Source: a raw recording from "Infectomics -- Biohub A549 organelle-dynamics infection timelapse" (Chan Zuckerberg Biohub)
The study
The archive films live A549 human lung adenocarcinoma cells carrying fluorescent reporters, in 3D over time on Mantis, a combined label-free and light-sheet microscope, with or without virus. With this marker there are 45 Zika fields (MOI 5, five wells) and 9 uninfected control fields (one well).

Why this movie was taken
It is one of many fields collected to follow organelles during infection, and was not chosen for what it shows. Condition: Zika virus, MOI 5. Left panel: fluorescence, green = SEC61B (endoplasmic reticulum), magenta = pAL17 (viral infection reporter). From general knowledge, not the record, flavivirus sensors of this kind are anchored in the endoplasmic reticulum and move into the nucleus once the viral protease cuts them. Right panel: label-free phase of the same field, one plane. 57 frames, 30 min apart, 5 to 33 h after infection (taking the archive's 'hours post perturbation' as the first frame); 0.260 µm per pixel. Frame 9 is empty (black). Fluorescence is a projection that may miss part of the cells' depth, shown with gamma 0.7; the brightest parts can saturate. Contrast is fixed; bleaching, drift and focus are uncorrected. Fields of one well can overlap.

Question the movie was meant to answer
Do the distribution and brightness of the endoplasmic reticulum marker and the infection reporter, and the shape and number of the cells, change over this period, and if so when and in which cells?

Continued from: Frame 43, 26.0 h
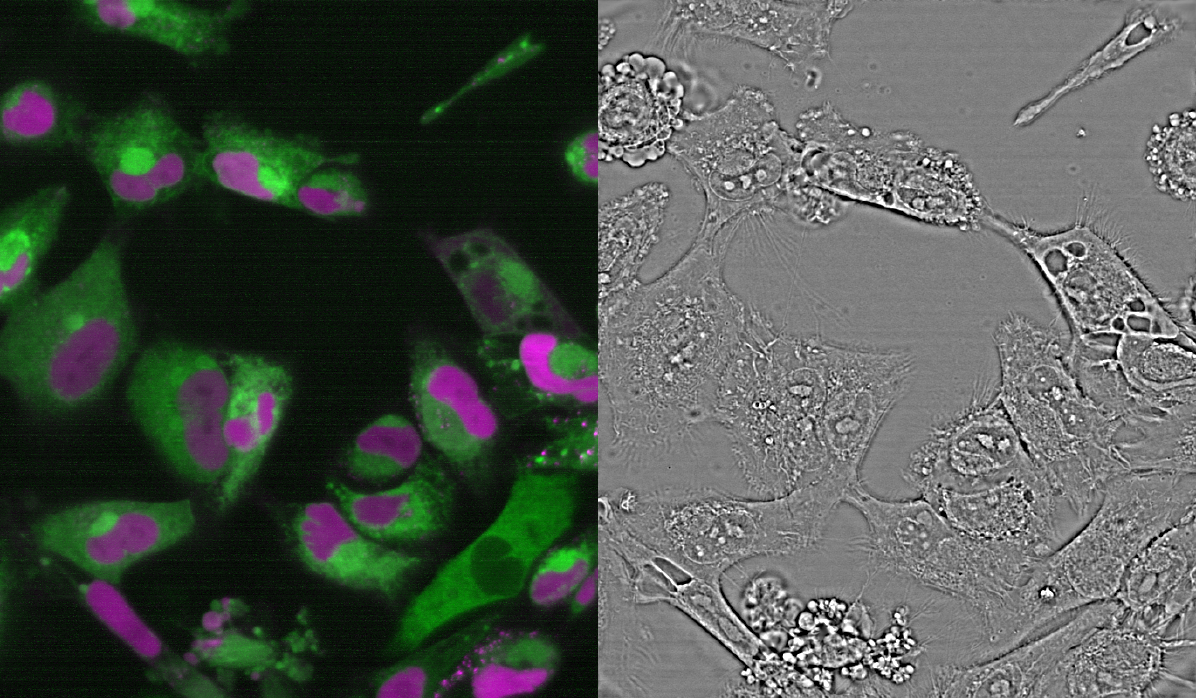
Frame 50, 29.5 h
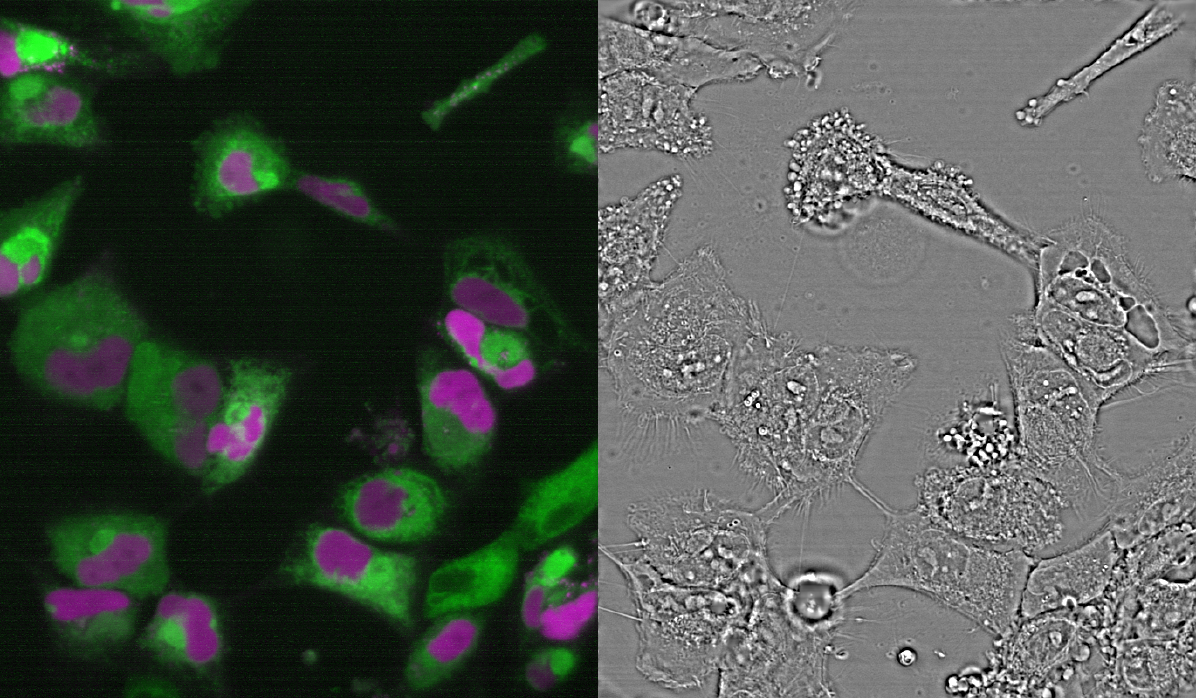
The SEC61B-bright cell that carries no detectable reporter has divided. It rounded up by 26.5 h, and half an hour later two SEC61B-bright daughters lay joined by a narrow bridge, which they still seem to share as they spread. Their ER stays even, as in uninfected A549 cells, but with no pAL17 to release, their dark nuclei say nothing about protease. Division with normal ER makes escape from infection plausible, no more.

The vacuolated rim cell argues against my reading that it was failing: its nucleus regained pAL17 from 26.5 h, to about half its former level, and stayed oval, and its cytoplasm kept a SEC61B network despite persistent vacuoles. Probably the nuclear envelope ruptured and resealed, with released reporter reimported. The reporter-positive cell low in the right-hand group was also ringed by clear vacuoles from 26.5 to 28.5 h and lost most of them by 29.5 h, so vacuolation here can reverse.

Its small reporter-positive partner, the other member of the first daughter pair, did die, between 27.5 and 28.0 h, leaving a blebbed remnant with little SEC61B and fading pAL17, as if its membranes failed.

The upper rim broke when one cell pulled away and its tether parted by 29.0 h. Its former neighbour then contracted and blebbed with an intact nucleus, consistent with released tension.

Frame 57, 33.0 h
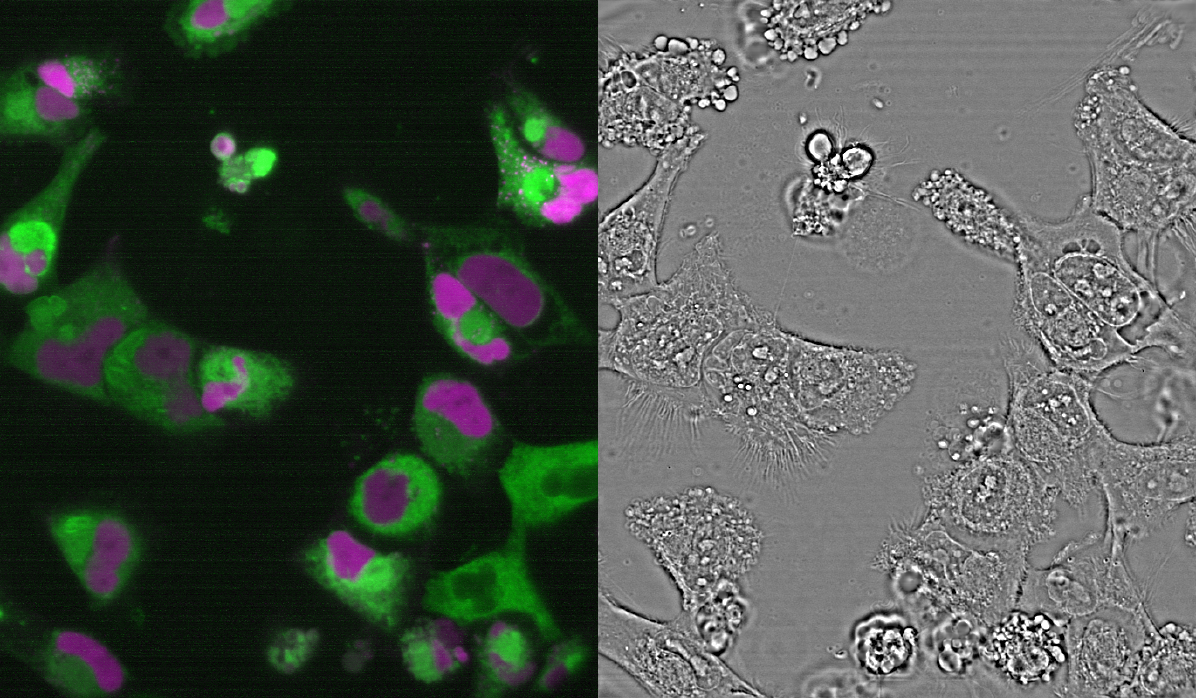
Death among reporter-positive cells is gathering pace, while the daughters that lack reporter altogether stay spread. The blebbing upper rim cell, born from the reporter-bright division at about 16.5 h, kept its nucleus through 31.0 h. By 31.5 h it was a smooth body without nuclear pAL17, and by 32.0 h it was breaking into separate bodies, one packed with SEC61B and another carrying pAL17, an apoptosis-like end. Its contraction, which I credited to released tension, may have been partly the prelude. Its small partner, the surviving first daughter, came free and retracted toward the next rim cell, and its nucleus shrank and dimmed.

Near the lower edge, a pAL17-bright cell, still flat at 32.0 h, rounded by 32.5 h and broke into blebs and nuclear fragments. A nearby rounded corpse drifted in loose, so I did not see it die.

The vacuolated rim cell survives: its vacuoles have shrunk while its nucleus has enlarged, by swelling, flattening or both. Two arriving cells have strongly reporter-filled nuclei wrapped around SEC61B balls, which fits Zika-driven ER gathering. The reporter-lacking daughters are still linked by a SEC61B-filled strand, six hours after dividing. Every clearly reporter-expressing survivor now holds more pAL17 in its nucleus than its cytoplasm, so no reporter-readable negative cell remains to show whether the signal predicts death.

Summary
Zika makes its proteins and remodels membranes at the ER. If pAL17 works like related sensors, viral protease releases it into the nucleus; a dengue version begins moving at about 8 h (PMC9640912). At 5 h the cells were spread, with SEC61B in ordinary perinuclear networks and pAL17 mostly in ER and puncta. Nuclear pAL17 reached or passed the cytoplasmic level in the first cells at about 8.5 h, in many by 14.5 h, and in the slowest sheet cell by 22 h, while cytoplasmic pAL17 faded. Meanwhile ER drew into dense masses beside the nucleus, from about 13 h in early responders, and nuclei bent or became lobed around them. Cells kept migrating, and a reporter-bright cell divided at about 16.5 h.

The first death, near 17 h, was a cell with no detectable reporter but clumped ER. Reporter-positive cells died at about 20, 23.5, 25.5, 28, 31.5–32 and 32.5–33 h. One SEC61B-bright cell with even ER divided at about 27 h and its daughters survived, but it carried no reporter, so its infection cannot be read.

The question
Largely answered for distribution. Nuclear pAL17 in tracked cells rose from roughly 0.5–0.8 of nearby cytoplasm to 2–9 times it, at different times (compare 5.0, 9.5, 14.5 and 22.0 h). By 33 h every reporter-expressing cell measured had shifted. In nuclei sampled from an uninfected field the ratio stayed at about 0.4–0.7 throughout. Infection therefore looks staggered in time; the only cells without the shift lack reporter. Relative to SEC61B, pAL17 in ER-rich regions fell nearly fourfold, but stayed level in an uninfected field. Compact ER balls were seen in infected but not in the two uninfected fields, whereas notched or lobed nuclei occurred in both, so nuclear shape alone is a weak sign. Average SEC61B brightness fell in both conditions and cannot be credited to virus. Cell-covered area rose from 55 to 63% by 14.5 h, then dropped to 41% by 33 h, while one uninfected field grew from 33 to 84%. Arrivals, departures and divisions prevent an exact count of cells lost. A second infected well looked the same, but without a direct viral marker cause is inferred.

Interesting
Compact ER masses bend or split nuclei. In other cells Zika condenses ER beside the nucleus into a ring or ball and makes the nucleus bean-shaped (PMC8699624), and in A549 cells replication vesicles cluster on one side of it (PMC13288479). I am fairly confident these are viral compartments, though one bar, compact from about 18 h, loosened after 24 h. Reports disagree on whether microtubules matter: they help organise the compartment (PMC8699624), yet its short-term movements do not need them (PMC10754076). Staining for double-stranded RNA and NS3, with electron microscopy and microtubule disruption, would test this.

The vacuolated lower spindle cell lost nuclear pAL17 at 24.0 h, regained about half of it from 26.5 h and survived. Its nuclear envelope probably ruptured and resealed, though focus, altered transport or new reporter could contribute. Confidence is moderate. A second nuclear-import reporter with labelled lamin or ESCRT-III would show whether it leaked and was repaired.

Recovery from blebbing was only temporary. The upper spindle cell recovered by 13 h and died at 20 h; the neighbour that slid up beside it recovered by 18 h and died at 23.5 h; one of the first daughters partly respread by 20.5 h and died at 28 h. Early blebbing may thus mark cells already under lethal stress, but three cells are few. A caspase reporter, myosin inhibition and matched controls would separate stress from death.

